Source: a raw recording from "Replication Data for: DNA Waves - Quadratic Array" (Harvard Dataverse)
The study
Cell-free polymer physics. Solutions of purified, stained DNA are driven by pressure through a square array of fixed micropillars and filmed; DNA length, concentration, buffer and pressure vary between recordings. Nothing is alive or enzymatically active.

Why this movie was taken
It is one of many recordings made to compare conditions, not chosen for its content, and may be uneventful. Here 10 kbp DNA at 422 ng/µL in 5x TE with beta-mercaptoethanol (inferred 3%) is driven at a nominal 500 mbar; when pressure was switched on or off is unknown. Widefield fluorescence, 10x, mid-array (inferred). Grey is DNA-bound dye (YOYO-1 per the paper); brightness roughly follows local DNA amount and illumination. Pillars (about 18 µm pitch) and walls are dark. About 1.60 µm/pixel (inferred). The excerpt has 225 consecutive raw frames, 21.0 ms apart, 12.63 to 17.35 s into a 30 s recording, exposure 19 ms. Contrast is fixed for this movie (gamma 0.8), so brightness cannot be compared between movies. Single molecules are not resolved, flow direction along the channel is not recorded, and fluid can pass several pillars between frames.

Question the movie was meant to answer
At this DNA length, concentration and pressure, how is DNA fluorescence distributed among the pillars, and does that distribution change over time?

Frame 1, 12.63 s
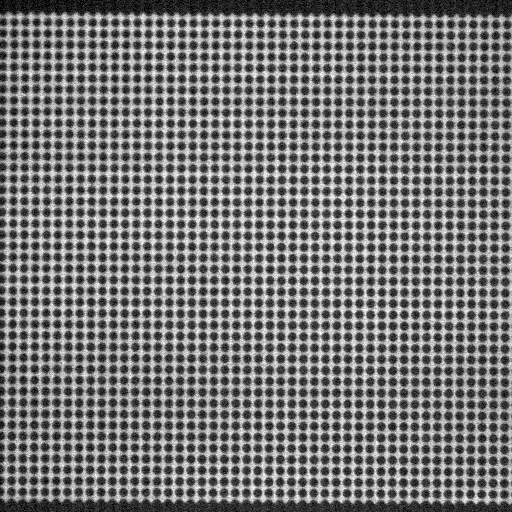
The system is a crowded solution of 10 kbp DNA pushed through a square forest of fixed pillars. Each bare molecule is only about 3.4 µm long when fully stretched, and as a relaxed coil is well under a micrometre across, so it is small beside the gaps of several micrometres between posts. At 422 ng/µL the solution is roughly three times above the concentration at which chains of this length begin to overlap, but still below the entanglement concentration (PMC6432451), so neighbours interpenetrate without entangling much. Flow past the posts should stretch the coils, which recoil if they have time before the next post. In longer DNA, this stored elastic stress is known to destabilise flow and gather DNA into moving dense and depleted bands. The recording asks whether short chains at a nominal 500 mbar do this too.

At this moment the DNA appears evenly shared from pillar to pillar and wall to wall, without a distinct band, depleted zone or clump. Within each repeat the signal is strongest among four pillars, as it also is in this solution at rest in a companion recording, so blur from the dark posts explains it better than accumulation. Of the narrow gaps, those between successive posts along the channel are about 12% brighter than those the lanes squeeze through. In the companion recording this contrast rises when flow starts, so part of it probably reflects flow. One frame alone cannot show whether the solution is moving.

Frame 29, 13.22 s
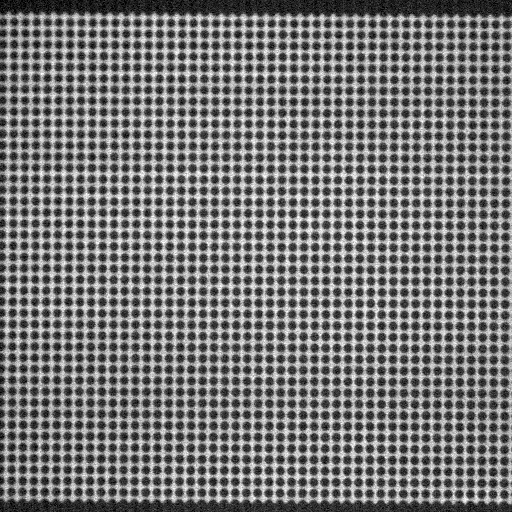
The solution is flowing, and fast, while its DNA stays evenly shared from pillar to pillar. The evidence is a passing tracer: a very bright streak enters the third lane from a side wall at 13.03 s, advances in nearly equal steps through seven successive exposures toward the array's left end, and leaves after 13.16 s. It covers about 27 pillar spacings in 84 ms, or roughly 6 mm/s. Its streak spans six to seven spacings, about what that speed would smear over a 19 ms exposure, so it is probably a small carried particle, perhaps a stained aggregate or debris, rather than a stretched 10 kbp molecule.

At that speed fluid reaches a new pillar about every 3 ms, probably comparable to the coils' relaxation time, so stretch could persist from post to post. Even so, no bands or depleted zones develop; any large-scale fluctuations must be too weak, small or blurred by flow to see.

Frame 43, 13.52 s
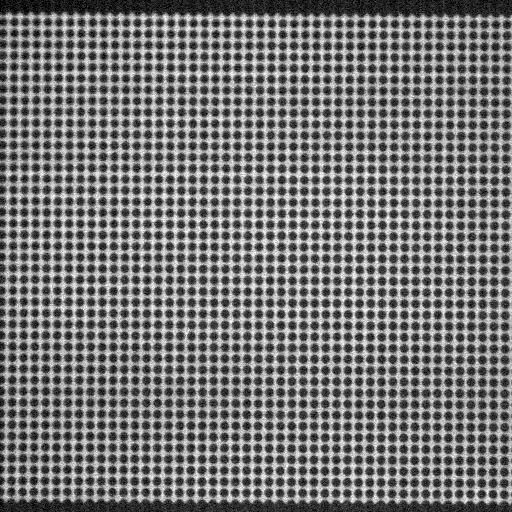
The DNA stays evenly spread, with no change larger than frame-to-frame noise. If the flow kept the roughly 6 mm/s suggested by the earlier tracer, solution would cross the roughly 46 pillar spacings in view in about 0.14 s, so this 0.3 s interval would have replaced the DNA in view about twice. The same even pattern would then come from fresh molecules rather than one lingering batch. No new tracer appears here, so these frames alone do not confirm that flow continued.

Nor does DNA build up on the posts: the modest excess of fluorescence between successive posts holds steady, which argues against progressive trapping or clogging over this time. The likely reason for the lack of bands is that chains this short store too little collective elastic stress. The 48.5 kbp DNA that forms waves in such arrays has a measured relaxation time of 1.43 s at a similar concentration (PMC10893274), whereas scaling from dilute longer DNA gives only several milliseconds for a 10 kbp chain. Weak waves that average out within one exposure remain possible.

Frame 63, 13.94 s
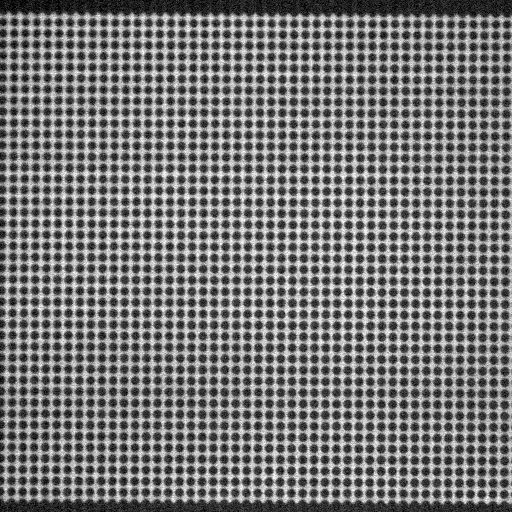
The DNA stays evenly shared from pillar to pillar, with no change beyond frame-to-frame noise. No band or depleted zone forms or passes, and lanes beside the walls stay as bright as before relative to those in mid-channel, so there is no sign that chains are migrating sideways or collecting along a preferred path.

Diffusion is unlikely to be erasing such patterns. A 10 kbp coil diffuses at roughly 1 to 2 µm²/s in dilute solution, and even if crowding speeds the decay of concentration differences a few-fold, smoothing over one pillar spacing should take seconds or longer, far more than the probable crossing time. Large bands made upstream should therefore survive into view, so their absence suggests that the flow is not making them. Overall brightness also holds steady under nearly continuous exposure, which fits bleached dye being replaced by fresh solution, but weak bleaching would look the same. No tracer confirms the speed here.

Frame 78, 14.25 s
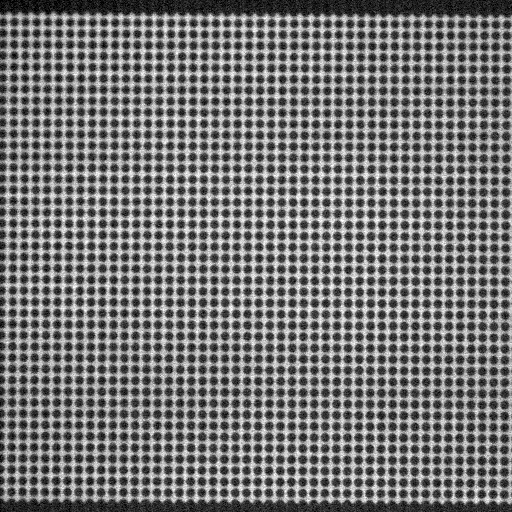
The solution is still flowing, and its DNA remains evenly distributed from wall to wall, with no bands, depleted zones or trapped material. A faint tracer shows the flow: a streak about seven pillar spacings long enters the lane beside the opposite side wall at 13.98 s, advances in equal steps toward the array's left end and leaves after 14.10 s, at about 6.5 mm/s. It is far dimmer than the first tracer, so it is probably a smaller stained aggregate or debris carried by the same flow.

This flow accompanies a weak standing pattern rather than bands. The gaps between successive posts stay about 12% brighter than the narrow passages along the lanes, in every exposure and at every post. DNA might be slightly richer in the sheltered gaps, but stretched, aligned chains in the lanes could also fluoresce less brightly because the dye is polarised, and posts bent or squeezed by pressure could add to it. Waves carried at the tracers' speed would move about six to seven spacings per exposure, so finer ones could be smeared away, while broader bands should still show.

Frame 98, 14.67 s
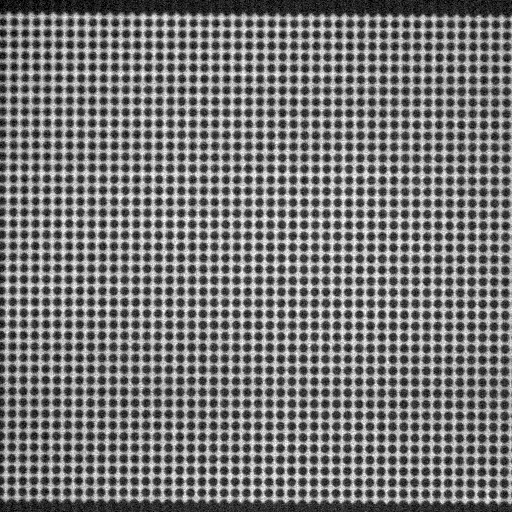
The DNA stays evenly shared from pillar to pillar, with no band, depleted zone, trapped material or clear tracer; the differences between moments are no larger than camera noise. If solution still moves at the earlier tracers' roughly 6 mm/s, about three view-lengths passed in this 0.42 s. The moments examined are closer together than the 0.14 s crossing time, so a broad, strong band carried through at that speed should have been caught at least once. This argues against occasional large bands as well as continuous ones, but only while that speed holds, and weak or fine fluctuations could still be missed.

Stretching of these short chains remains plausible but unseen. Fluorescence at this scale mainly reports how much DNA is present, although aligned chains may also look somewhat dimmer, so brightness alone cannot measure how extended the molecules are.

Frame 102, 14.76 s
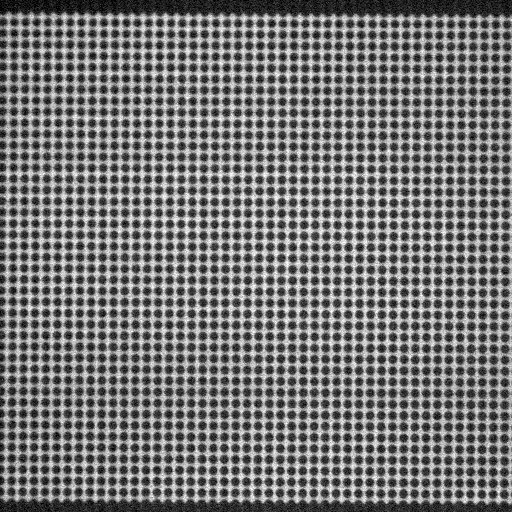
The DNA stays evenly shared from pillar to pillar, with no visible redistribution over these 84 ms and no clear tracer to test whether the flow continues. Successive exposures are 21 ms apart here, so at the earlier tracers' roughly 6 mm/s the solution would advance about seven spacings per exposure and cross some 60% of the view. A strong band broader than that would keep its identity and step along the array, but the brighter and darker patches do not persist or travel. Brief, fast-moving bands are therefore unlikely in this interval, while fine or weak waves remain untested.

The faint standing pattern around each post does not change: fluorescence stays about 12% higher between successive posts than in the passages beside them. The upstream and downstream faces of the posts differ by about as much as they do at lower pressure or at rest, where optics alone could produce it, so any wake depletion must be slight. Gaps sheltered behind posts are not emptied of DNA here, unlike the stable DNA-poor dead zones reported for longer DNA in such arrays (PMC10603618).

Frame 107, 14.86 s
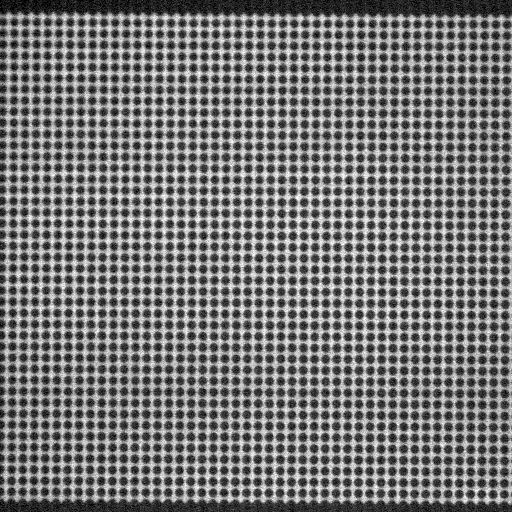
The DNA stays evenly shared among the pillars, with no visible redistribution over these 105 ms. No band, depleted zone or tracer appears, and small brightness differences do not persist or advance from one exposure to the next.

Together with the preceding interval, this gives about 0.19 s of consecutive exposures. If the solution still moves at the earlier tracer's roughly 6 mm/s, that is more than one full crossing of the view, so the DNA present at the start has been replaced by solution from upstream. A broad, strong band arriving with that solution would have been seen in several successive exposures. The incoming DNA therefore appears as well mixed as the DNA it replaced, which fits short chains whose elastic stress is probably too weak to gather them into bands. With no tracer, the replacement is inferred, and near-stationary uniform DNA would look the same.

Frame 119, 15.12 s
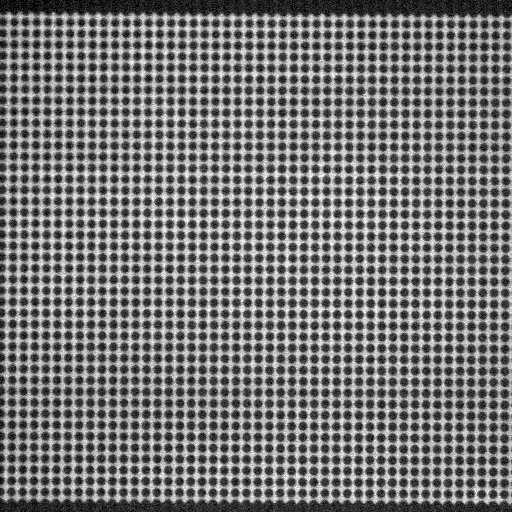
The DNA stays evenly shared from pillar to pillar. No band, depleted zone, trapped material or tracer appears over this 0.26 s, and the small brightness differences look like camera noise. If the solution still moves at the earlier tracers' roughly 6 mm/s, it has crossed the view nearly twice.

Inertial stirring is unlikely to be what keeps it even. At that speed, in gaps of several micrometres, I estimate a Reynolds number well below 0.1, so the flow should be smooth unless elastic stress from stretched chains disturbs it. With diffusion also slow, the simplest explanation is that DNA reaches this part of the array already well mixed, although the entrance is not seen, and that little acts to separate it. Even brightness does not prove the flow itself is steady, however: weak elastic fluctuations could bend streamlines without changing local DNA amount, and without a tracer they would be invisible here.

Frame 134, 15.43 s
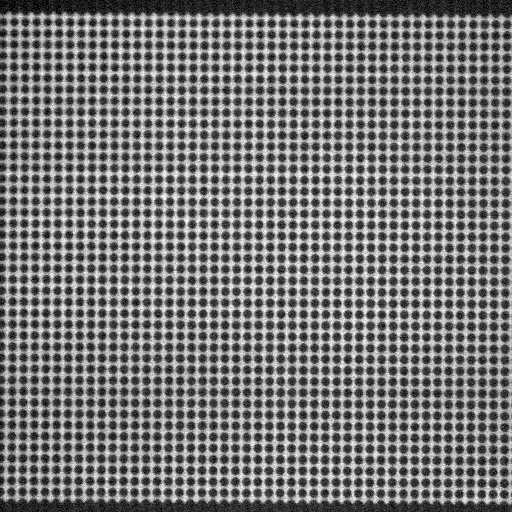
The DNA stays evenly shared from pillar to pillar, with no band, depleted zone, trapped material or tracer over this 0.31 s; the differences between moments are no larger than camera noise. Sampled moments are at most about 63 ms apart, less than half the crossing time at the earlier tracers' roughly 6 mm/s, so a broad, strong band carried at that speed should have appeared at least twice.

If the view is mid-array, as inferred, this solution has already passed many posts upstream. Any tendency of stretched chains to gather would have had repeated chances to build before reaching the view, so its absence suggests that disturbances fade or never grow, rather than that they lack time to develop. No tracer confirms continued flow in this interval.

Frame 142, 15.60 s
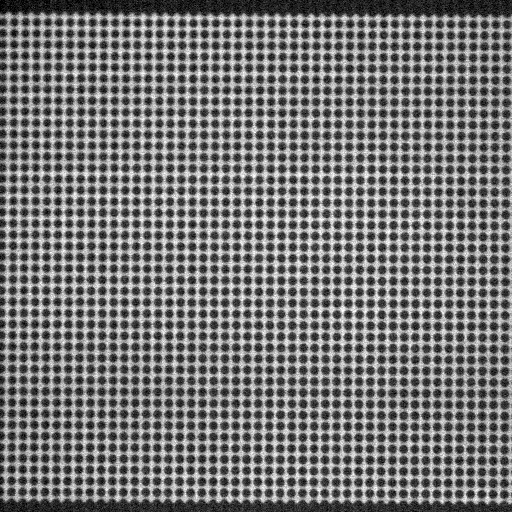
The DNA stays evenly shared among the pillars over these 0.17 s. No band, depleted zone, trapped material or tracer appears, and brightness differences do not persist between moments beyond camera noise. At the earlier tracer's roughly 6 mm/s, this covers slightly more than one crossing of the view, so it adds one more probable refill of well-mixed solution to the record.

Steady brightness is weak evidence that this refilling continues. Beta-mercaptoethanol, inferred to be in the buffer, is commonly added to slow dye bleaching and light-induced DNA breakage, so even stationary DNA might dim too little to notice over a few seconds. What the frames support more firmly is that these short chains, whether or not flow stretches them, are not being visibly gathered or separated at this scale.

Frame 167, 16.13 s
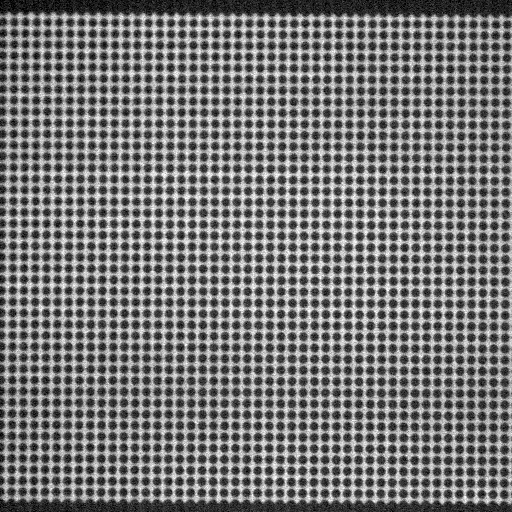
The solution is still flowing in mid-channel, and its DNA stays evenly shared from pillar to pillar over this 0.53 s. A very faint tracer, barely above camera noise, crosses a lane near the middle of the channel at 15.70 to 15.81 s, moving toward the array's left end in equal steps through six successive exposures. Its speed, about 7 mm/s, is slightly above that of the tracers near the walls, so fast flow is not confined to the wall lanes. At such speeds the solution would have crossed the view about four times in this interval.

No band, depleted zone or trapped material comes with it, and other small brightness differences do not persist. The tracer's dimness says something about the sample: carried particles range from very bright to scarcely detectable, so small stained aggregates or debris are probably present without being common, and still fainter ones would be missed. The short chains themselves are not being visibly clumped by flow or crowding. Steady flow of well-mixed DNA is now the better-supported reading, because uniform DNA at rest would not carry a particle through.

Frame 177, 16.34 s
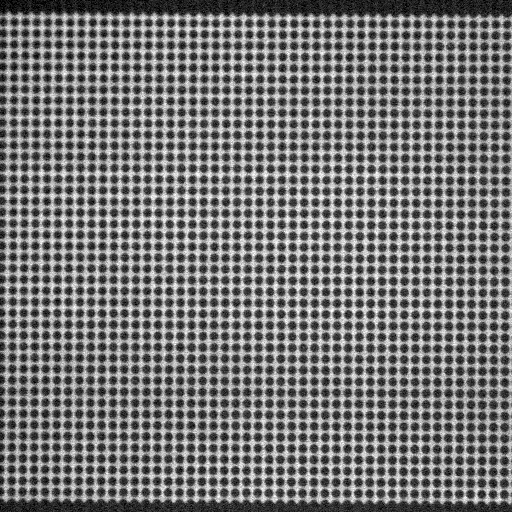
The DNA stays evenly shared from pillar to pillar over this 0.21 s. No band, depleted zone, trapped material or tracer appears, and the fine brightness differences change from moment to moment like camera noise. At the earlier tracers' roughly 6 mm/s, solution would move about 14 pillar spacings in the longest gap between sampled moments, roughly a third of the view, so a broad, strong band should have appeared several times as it crossed.

The array is several percent dimmer toward both of its ends than in the middle, and this shading stays put. A DNA gradient carried by such fast flow would have shifted or left the view, and one running along the channel would not fall off alike upstream and downstream, so uneven illumination is the likelier cause. The short chains therefore still show no sign of collective gathering, although no tracer confirms the flow in this interval.

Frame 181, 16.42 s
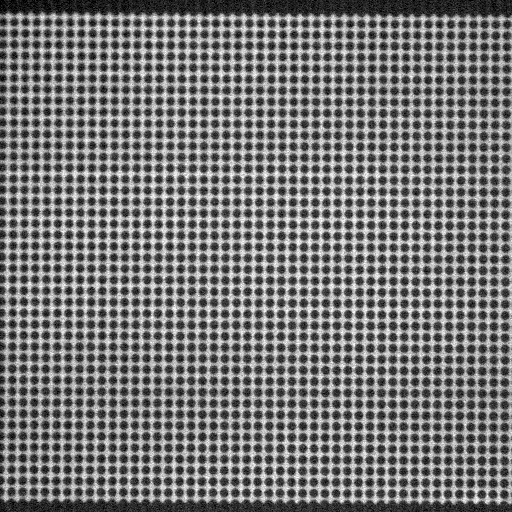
The DNA stays evenly shared from pillar to pillar over these 84 ms. Through five consecutive exposures, no band, depleted zone, trapped material or tracer appears. Even where the signal varied most, the bright and dark specks are replaced from one exposure to the next rather than persisting or moving along the lanes, as camera noise would be.

At the earlier tracers' roughly 6 mm/s, solution would cover about 60% of the view in this time, so a broad, strong band would have stepped visibly along the array. The short chains therefore still show no collective gathering.

The dye is unlikely to alter this much. YOYO-1 lengthens DNA by about 0.5 nm per bound molecule (PMC3799460); at the one dye per 50 base pairs used in a related study (PMC10893274), that adds only about 3%, far too little to make 10 kbp chains behave like the much longer DNA that forms bands.

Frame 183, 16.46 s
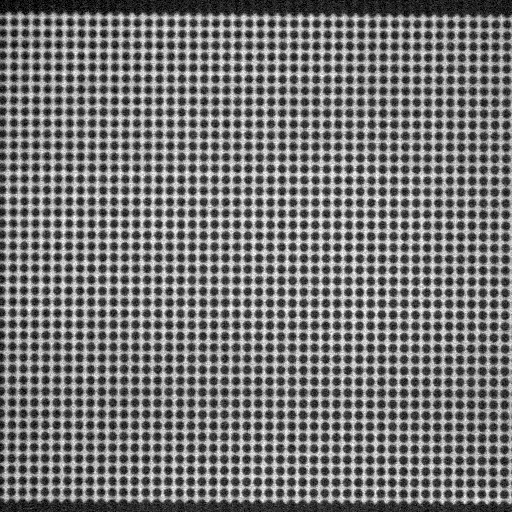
The DNA stays evenly shared among the pillars over these 42 ms. Across three consecutive exposures, no band, depleted zone, trapped material or tracer appears, and even where the signal differed most, the specks are replaced from one exposure to the next, like camera noise.

Together with the preceding interval, this makes 126 ms without a skipped exposure. If the earlier tracer's roughly 6 mm/s still holds, solution has advanced about 42 spacings, some 90% of the view, so a broad, strong band entering early in that time would have been followed across most of the array. The short chains are therefore probably carried along without being gathered by whatever elastic stress they develop. Continued flow is still inferred, and weak or fine fluctuations could be missed.

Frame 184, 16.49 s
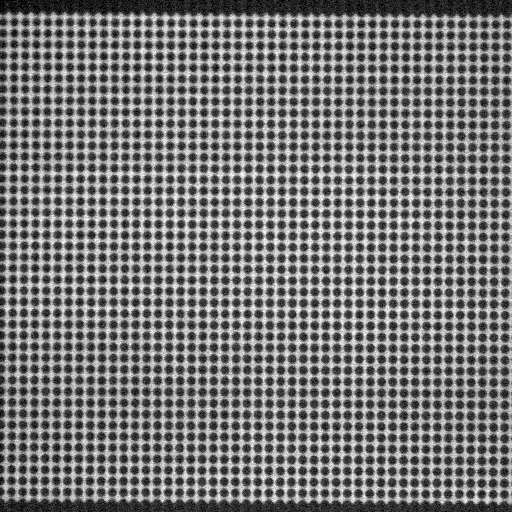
The DNA stays evenly shared from pillar to pillar across this single 21 ms step. No band, depleted zone, trapped material or tracer appears, and the specks that differ most do not persist or shift along the lanes, as expected of camera noise.

The unbroken run of exposures now reaches about 147 ms, just over one crossing of the view at the earlier tracers' roughly 6 mm/s. If that speed holds, all the DNA in view at the start has been replaced without a broad, strong band arriving.

That speed is a fair guide across the channel. The earlier tracers ran close to each side wall and near the middle, yet their speeds differed only from about 6 to 7 mm/s, as expected in dense post arrays, where drag on the posts generally makes flow nearly uniform apart from a thin layer at the walls. Whether the flow continues in this step is still inferred.

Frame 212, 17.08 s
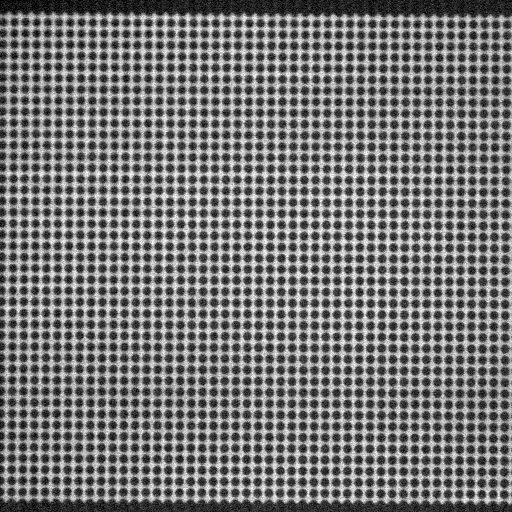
The solution is still flowing fast, and its DNA stays evenly shared from pillar to pillar. Another tracer shows this: a very bright streak about six pillar spacings long enters the lane between one side wall and the first row of posts at 16.60 s, advances in nearly equal steps through eight successive exposures, and leaves at 16.75 s. It moves toward the array's left end at about 5.5 mm/s, the same direction as the earlier tracers. It is slower than the faint one seen in mid-channel, as wall drag would produce, although particle size and height in the channel could also matter.

This strengthens the case for continued flow through the uneventful stretch. The particle is probably a stained aggregate or debris rather than gathered 10 kbp chains: no band accompanies it, and it leaves no visible deposit or depleted trail. Fast transport without banding is therefore better supported than stalled, uniform DNA.

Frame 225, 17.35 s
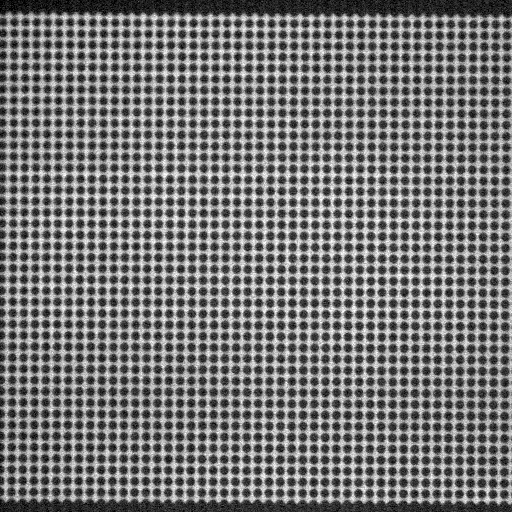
The DNA stays evenly shared from pillar to pillar to the end of the excerpt. No band, depleted zone, trapped material or tracer appears over this 0.27 s, and even where the signal differs most, the specks do not persist or travel beyond camera noise. At the tracers' roughly 6 mm/s, this is about two more crossings of the view.

Taken over the whole 4.7 s, that speed would bring some 34 view-lengths of solution past these posts without any visible change in how DNA is distributed. For 10 kbp chains under these conditions, the answer to the recording's question is an even, steady distribution along and across the array, with a small fixed difference around every post: about 12% more signal between successive posts than in the passages along the lanes, which has not changed appreciably from start to finish. The chains probably stretch in the lanes but build too little collective elastic stress to gather into the bands known from longer DNA. Flow is directly supported only around the four tracers, although the unchanging pattern around the posts suggests that it stayed steady between them. This recording alone cannot show that chain length is the cause; weak or fine fluctuations also remain possible.

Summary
Pressure pushes a crowded solution of purified 10 kbp DNA through fixed pillars. Flow around each post should stretch the coils, which recoil as they relax. In longer DNA, such elastic stress is known to gather molecules into bands. Here the DNA stayed evenly shared from pillar to pillar and wall to wall from 12.63 to 17.35 s, with no band, depleted zone or deposit. Differences between frames looked like camera noise, and the fixed dimming toward both ends of the view is probably uneven illumination.

Four tracers revealed motion, all toward the array's left end: bright ones at 13.03–13.16 s (5.8 mm/s) and 16.60–16.75 s (about 5.5 mm/s) near one side wall, a faint one beside the opposite wall at 13.98–14.10 s (about 6.5 mm/s), and a very faint one in mid-channel at 15.70–15.81 s (about 7 mm/s). In companion recordings of this solution, tracers moved at about 2 mm/s at 200 mbar and about 20 mm/s at 1500 mbar, so speed follows pressure. At about 6 mm/s throughout, some 34 view-lengths of solution passed without visible redistribution. The chains may have stretched, but probably generated too little collective stress to form bands. Their shape was not resolved, and flow between tracers is inferred.

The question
At this length, concentration and nominal pressure, DNA fluorescence fills the spaces among pillars evenly from repeat to repeat, and its distribution does not change. The movie answers this clearly for broad patterns: a travelling wave about ten or more pillar spacings long and only 1% of the mean brightness should have stood out, and none was found. Around each post there is a small fixed difference: the gaps between successive posts along the flow are about 12% brighter than the passages the lanes squeeze through. Brighter junctions among four posts also appear at rest, so they are probably blur, not accumulation.

It answers only partly for weaker or finer patterns, which noise or motion during the 19 ms exposure could hide. It cannot show when pressure changed, what happened outside the excerpt, or whether short chain length causes the evenness.

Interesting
1. Rare objects of very different brightness travel with the DNA. They could be stained aggregates or debris. Two ran in the lanes next to opposite walls, one in the third lane and one in mid-channel, so four passages show no firm wall preference. Confidence is high for the two bright tracers and the one beside the opposite wall, moderate for the mid-channel one, and low about identity. Filtering the sample, nuclease treatment and counting many passages would test this.

2. Flow seems to create the small contrast between sheltered gaps and lanes. It is about 1% at 100 mbar, 11% at 200 mbar and 12% here, and in a recording where flow starts it rises from 9% to 19%. DNA could be slightly depleted in the lanes, aligned chains could fluoresce less because the dye is polarised, or pressure could deform the posts. Confidence is high that the contrast is real and low about its cause. Polarised imaging, and a free dye as a control, would test it.

3. The coils' estimated relaxation time of several milliseconds is similar to the roughly 3 ms between posts, yet no bands appear. The 48.5 kbp DNA that forms waves relaxes in 1.43 s at a similar concentration (PMC10893274). Some stretching alone may therefore be insufficient for banding. Confidence is low, since the short-chain time is only scaled. Measuring relaxation, imaging sparsely labelled molecules with short exposures, and varying length and pressure separately would test it.

